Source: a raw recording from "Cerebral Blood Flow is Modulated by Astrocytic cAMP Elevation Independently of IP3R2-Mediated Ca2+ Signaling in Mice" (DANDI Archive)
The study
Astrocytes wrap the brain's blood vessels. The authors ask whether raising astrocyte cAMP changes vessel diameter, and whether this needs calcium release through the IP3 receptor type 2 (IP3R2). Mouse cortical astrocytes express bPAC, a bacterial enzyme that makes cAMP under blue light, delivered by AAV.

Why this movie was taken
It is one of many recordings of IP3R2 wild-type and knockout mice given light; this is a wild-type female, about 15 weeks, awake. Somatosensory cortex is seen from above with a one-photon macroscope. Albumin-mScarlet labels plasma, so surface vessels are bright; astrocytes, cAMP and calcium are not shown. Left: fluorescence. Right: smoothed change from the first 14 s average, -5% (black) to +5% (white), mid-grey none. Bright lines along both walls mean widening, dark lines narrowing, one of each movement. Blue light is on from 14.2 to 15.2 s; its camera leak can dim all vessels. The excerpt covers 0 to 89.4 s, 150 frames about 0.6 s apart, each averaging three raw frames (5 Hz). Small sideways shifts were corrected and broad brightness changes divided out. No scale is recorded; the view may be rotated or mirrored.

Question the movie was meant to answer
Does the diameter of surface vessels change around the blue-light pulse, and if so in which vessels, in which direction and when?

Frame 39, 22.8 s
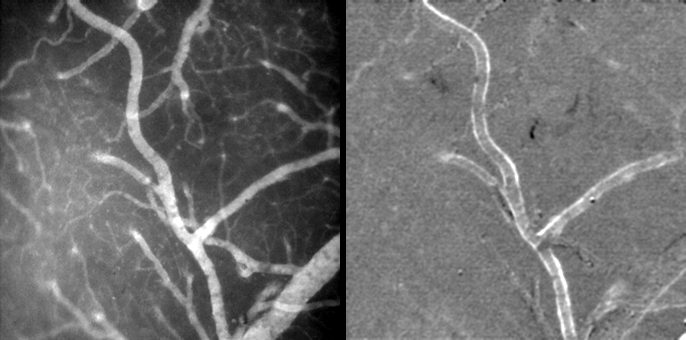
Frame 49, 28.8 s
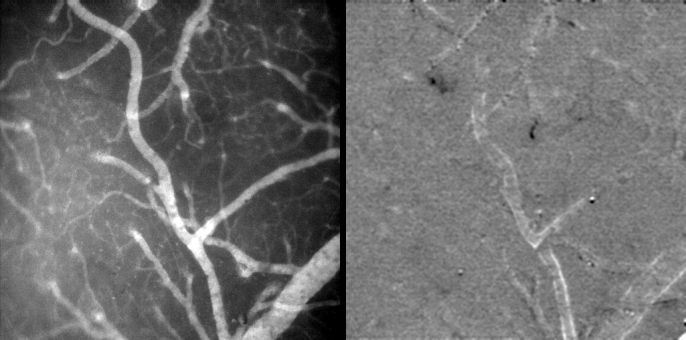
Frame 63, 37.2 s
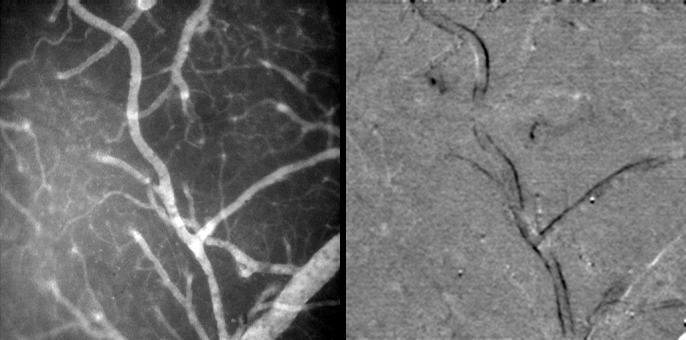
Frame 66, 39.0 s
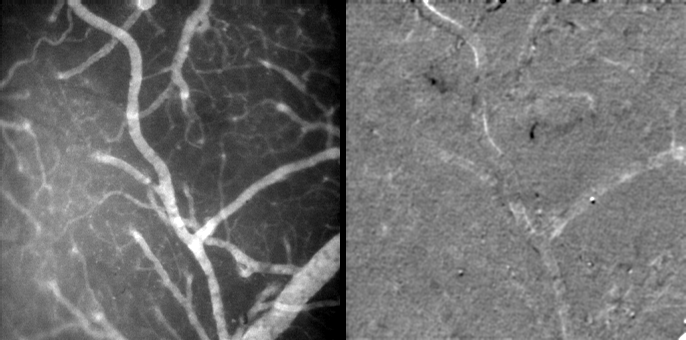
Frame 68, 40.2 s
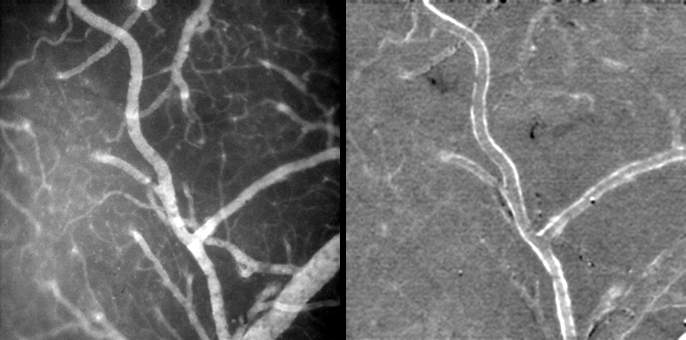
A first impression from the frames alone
A capillary limb loses its plasma signal in one step and does not recover. Frames: the limb is not clearly dark at 20.4 s, is strongly dark by 22.8 s (the notes place the step between 21.0 and 22.2 s), and stays dark to 89.4 s through every arterial dilation and constriction. The other limb shows no such step. Known: plasma label is excluded by red cells, and capillaries can stall. Inference: red cells entered a limb that had carried mostly plasma, or packed there in a stall or behind a white cell, so flow in the loop may have been rerouted. It begins during the arterial dilation, about 7 s after the pulse, but one event cannot separate light, dilation and chance.

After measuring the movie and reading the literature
A slow capillary's plasma pocket is suddenly swept out
One tiny brain vessel held a slowly shifting pocket of bright plasma for over 20 seconds, then lost it within about half a second and took on its neighbours' brightness, more likely because a temporary blockage cleared than because one formed, though flow itself could not be measured.

Flow was not measured here, and the test of restored flow is not clean, so what follows is a likely reading, not a proof.

Plasma is labelled and red cells are not, so a capillary is bright where it holds plasma and dimmer where red cells pass. The first reader saw one limb of a small loop go dark at about 22 s and suggested that red cells had entered or packed there.

The change is real. Of seven capillary segments measured, only this one steps down: by 22 display units, against under 2 in the other six. It happens between 21.0 and 22.2 s and lasts to the end. Movement near the step is about 0.06 px or less. Two nearby spots dim by 2-3 units and local sharpness falls slightly, too little to explain a drop of 20-28.

The limb was unusual before the step, not after. It began bright and ended at the level of the adjoining limb, 92 units, well above tissue. Its contents shifted at 9.6-12 s, before the light pulse, and a boundary between plasma and cells then crept toward the upper junction at 0.20-0.29 px/s before the segment was swept out. Such slow rearrangement marks it out: the ratio of slow to fast change is 2.5-3.6 before the step and 1.1-1.3 after, against 0.9-1.6 in the six others apart from one that steps itself. I read this as a near-stalled capillary reopening, at about 0.6.

Two measurements speak against it. A stable brightness pattern is no proof of a stall, since most other capillaries show one too. And after the step the limb's pattern still changes over a minute, more than in five of six others, so a second slow or packed state, as the first reader proposed, remains possible.

Another wild-type mouse, rec_16130398, shows a like event: one of five other movies. Its boundary creep is less firm. Three movies show no clear case and the knockout movie cannot be read.

Cause is untested. The contents moved before the pulse, so light is not shown to matter; two events on a fluctuating artery cannot test dilation.

Processing could not readily make the step, as registration and broad brightness division act on wide areas and the values are not clipped. But averaging three frames hides single red cells, and the 89 s excerpt hides when the pocket formed and what came later.

The nearest paper opened, PMC10495839, already describes stalls and their decline around arterial dilation. The source paper could not be read. Only the creep before release may be new, from two selected events.

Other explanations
(1) First reader's version, red cells arrive and pack or creep in another stalled state: about 0.25. For: slow profile change after the step. Against: end level equals the neighbour's, and short-term rearrangement stops. (2) Slow plasma-rich flow, then red cell entry by a change in plasma skimming: about 0.12. For: plasma-bright lumen that was moving slightly. Against: dark gaps and a boundary creeping only 0.2-0.3 px/s. (3) Motion, focus, bleaching or processing artefact: about 0.03; six other segments step by under 2, shift about 0.06 px or less, against it a slight sharpness fall. Causes, all untested: light or astrocyte cAMP (contents first moved before the pulse; no unlit control opened); arterial dilation (diameter percentile 0.97 at frame 20 and 0.73 at frame 37, but slope percentile 0.17 and 0.77; two events); a leukocyte plug (no cell label).

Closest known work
Nearest: PMC10495839 (opened, passages), Bessel two-photon imaging of mouse cortex. Same: stalls seen as stationary red cell shadows in labelled plasma, by intensity along the capillary against time; most last under 8 s; stall prevalence falls around arterial dilation. Differs: two-photon, about 200 capillaries, no astrocyte stimulation; the passages read do not describe boundary creep before release. Left as new: at most that creep, in 2 events. PMC12340613 (opened, passages): spontaneous stalls with oxygen, mostly brief. PMC5919759 (opened, passages): obstructions over 20 min that recanalise; much longer. PMC5290324 (abstract only): light itself dilates arterioles in naive mice. PMC8754422 (abstract only): stalling review.

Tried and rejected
Frame-to-frame profile correlation as proof of a stall: failed its control, since other capillaries score as high. My earlier statement that the fixed pattern is gone afterwards is withdrawn: the later profile is flatter but also stable over short times (0.67-0.78) and drifts over 60 s. Temporal noise as a flow test: camera noise dominates. Arterial dilation: two events, slopes disagree. Field-wide rank of the frame-37 step without a stability criterion: 290 pixels exceed it, probably arterial walls. Other hits: main (248,113) brightens by about 10 near frame 68, and 398 (52,78) near frame 128 as a dark plug-like band goes; plausible reperfusions, not counted. 419 (237,182) unclear.

